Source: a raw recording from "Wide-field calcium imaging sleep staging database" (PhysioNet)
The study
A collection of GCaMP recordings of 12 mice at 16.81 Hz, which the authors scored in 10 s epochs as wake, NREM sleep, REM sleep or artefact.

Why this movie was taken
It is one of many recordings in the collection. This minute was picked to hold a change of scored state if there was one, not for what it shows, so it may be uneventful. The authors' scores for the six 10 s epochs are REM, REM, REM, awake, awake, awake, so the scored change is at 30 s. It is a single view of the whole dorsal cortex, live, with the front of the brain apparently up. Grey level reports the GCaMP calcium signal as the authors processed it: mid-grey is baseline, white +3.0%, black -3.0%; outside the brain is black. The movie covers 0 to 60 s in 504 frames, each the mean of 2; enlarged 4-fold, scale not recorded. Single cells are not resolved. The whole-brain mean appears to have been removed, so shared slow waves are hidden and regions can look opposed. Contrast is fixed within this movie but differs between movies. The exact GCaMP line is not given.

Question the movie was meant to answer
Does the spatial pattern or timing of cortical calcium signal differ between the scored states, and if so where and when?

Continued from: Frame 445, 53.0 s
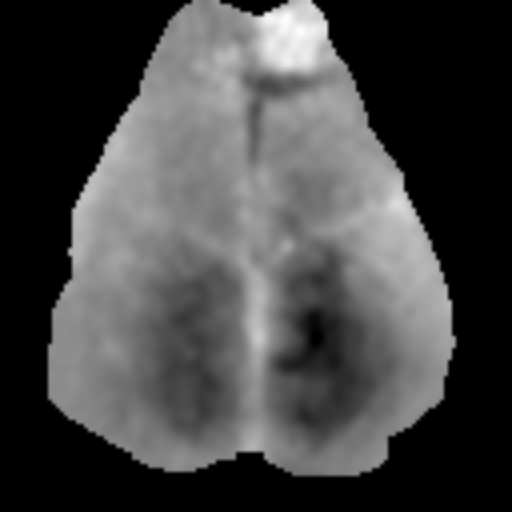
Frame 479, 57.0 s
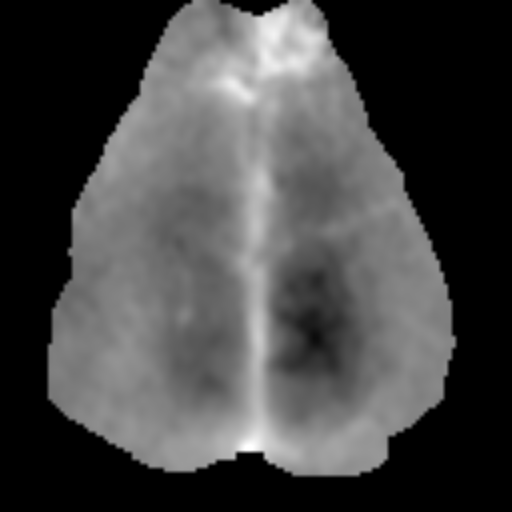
The posterior cortex reaches the floor of its seventh suppression and then recovers slowly, still in scored wake. Visual cortex turns first, from about 53.1 s; parietal cortex sinks further to 53.7 s, stays low through 54.3 s, and rises over more than two seconds with no abrupt closing step. The parietal patch goes deeper than in any earlier wake episode, reaching the display floor, but the low area is narrower than in the fifth suppression and centred on the medial parietal areas. The smooth rise fits receding blood volume or gradually returning firing.

The patch shrinks to its new form, a low centre with branches radiating from it, and is far from cleared at 57.0 s. The branches suggest surface vessels, though a local lag in firing remains possible.

Medial sensorimotor cortex, lightened at the fast fall, drops on both sides by 54 s and mostly stays down, again trailing visual cortex. The sagittal sinus is palest near the cortical floor, as removal of a falling brain-wide signal could produce. The frontal veins' low arms retract while the opposite arm brightens from 55.0 s, probably through a small shift or changing blood content.

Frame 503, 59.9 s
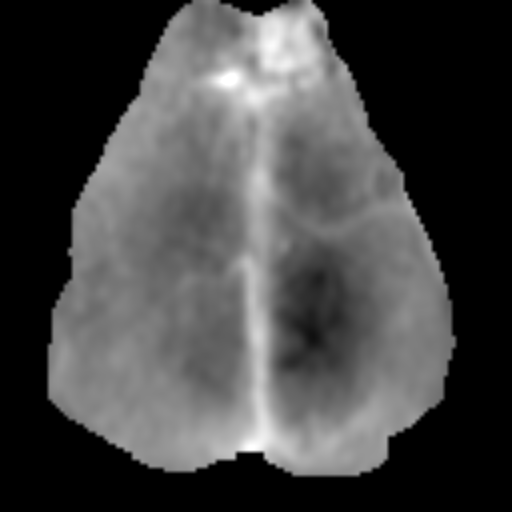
The posterior cortex stops recovering and partly sinks again as the recording ends, still in scored wake. The parietal patch stays low through 58.3 s, deepens and widens to about 59.0 s, and eases slightly by 59.9 s, while the opposite parietal-visual cortex stays only mildly low and visual cortex near baseline. This one-sided change is too brief to call an eighth suppression. Medial sensorimotor cortex dips on both sides, so the two regions again share a process, perhaps blood volume or reduced firing.

The frontal pole and sagittal sinus fade together at about 58.3 s and recover within a second, probably through a slight shift or pressure change. The oblique line then sharpens alongside a sharp sinus, so the two need not change in opposite ways.

Across this minute, similar posterior suppressions recur in scored REM and wake, with no switch at 30 s. Yet the cortex does not end as it began: since the sixth suppression the parietal patch and medial sensorimotor cortex have stayed lower beside a pale sinus, and the patch has changed form. This late-wake pattern may reflect changed regional firing, vessel tone after waking or a new brain position; mean removal and a single transition leave this open.

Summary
Cortical neurons take up calcium when they fire, so GCaMP reports pooled activity, while blood absorbs its light (unless already corrected for) and brain movement distorts it. Thalamic, callosal and modulatory inputs can change both hemispheres together. The cortex began near baseline (0 s). Parietal and visual areas then fell repeatedly on both sides, while lateral margins and one side of the frontal pole often rose. In scored REM, falls began near 5.4 and 11 s, with a much weaker one from about 17 s, and weakly reversed by 28.4 s. A fourth fall started at about 28.8 s, paused across the scored awakening and deepened from 32 s; three more began near 36, 43 and 49-50 s, with near-complete recovery at 42.0 s. The fifth (38.6 s) covered most posterior cortex and the seventh (54 s) was deepest in parietal cortex. In all six clear episodes visual cortex turned first, then parietal, then medial sensorimotor cortex. One parietal patch was repeatedly deepest and slowest to recover, and changed form from about 50 s. Gradual phases fit changing firing or blood volume. Abrupt phases, with changes along the sagittal sinus or frontal veins, probably include brain movement or pressure change.

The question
Partly. Nothing switches at the scored awakening: posterior cortex starts falling at 28.8 s, pauses at 30.6-32 s and sinks on. The main suppression occurs in REM (5.4-10.0, 11-14 s) and wake (36-42, 43-47 s), so it marks neither state here, and four episodes against three show no difference in timing. A spatial difference does develop later in wake, from about 42-46 s and strongest after 50 s: the parietal patch and medial sensorimotor cortex sit lower, beside a pale sinus, than in REM or early wake. In a second recording of this mouse and one of another mouse with the same scores, posterior cortex also fell relative to the rest from about 5-10 s after the scored change, without comparable deep suppressions in REM. In other mice, retrosplenial and visual cortex are relatively more active in REM (PMC9653484), which fits the posterior fall but not the lower sensorimotor signal. Mean removal, vascular signals and 10 s scoring leave the neuronal share unresolved.

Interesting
1. Posterior cortex is suppressed repeatedly, at irregular intervals of about 4-15 s, across both states. This could be fluctuating arousal acting on firing, brief unscored arousals within REM, or arteriole tone changing blood volume. I am confident it recurs, but not of its cause. Simultaneous haemoglobin reflectance, pupil size and analysis with the brain-wide mean restored would test this.

2. One parietal patch is low in one hemisphere at 0, 10.0 and 42.0 s, and faintly at 28.4 s, with branches around a paler island, then becomes a radiating low after 50 s. Surface vessels are likely; a changed brain position or local activity could explain the new form. Uneven expression alone is less likely, as the signal is a change from baseline and the patch is far weaker in the mouse's other REM recording. A vessel map, a calcium-insensitive GFP control and local electrodes would separate these.

3. The frontal veins flip between high and low, sometimes as the sinus blurs and cortex steps abruptly (8.2, 38.2, 41.3 s). Small brain shifts or venous pressure changes are probable, but the link is loose. Muscle activity, breathing and registered raw frames would show whether body movement precedes each step.

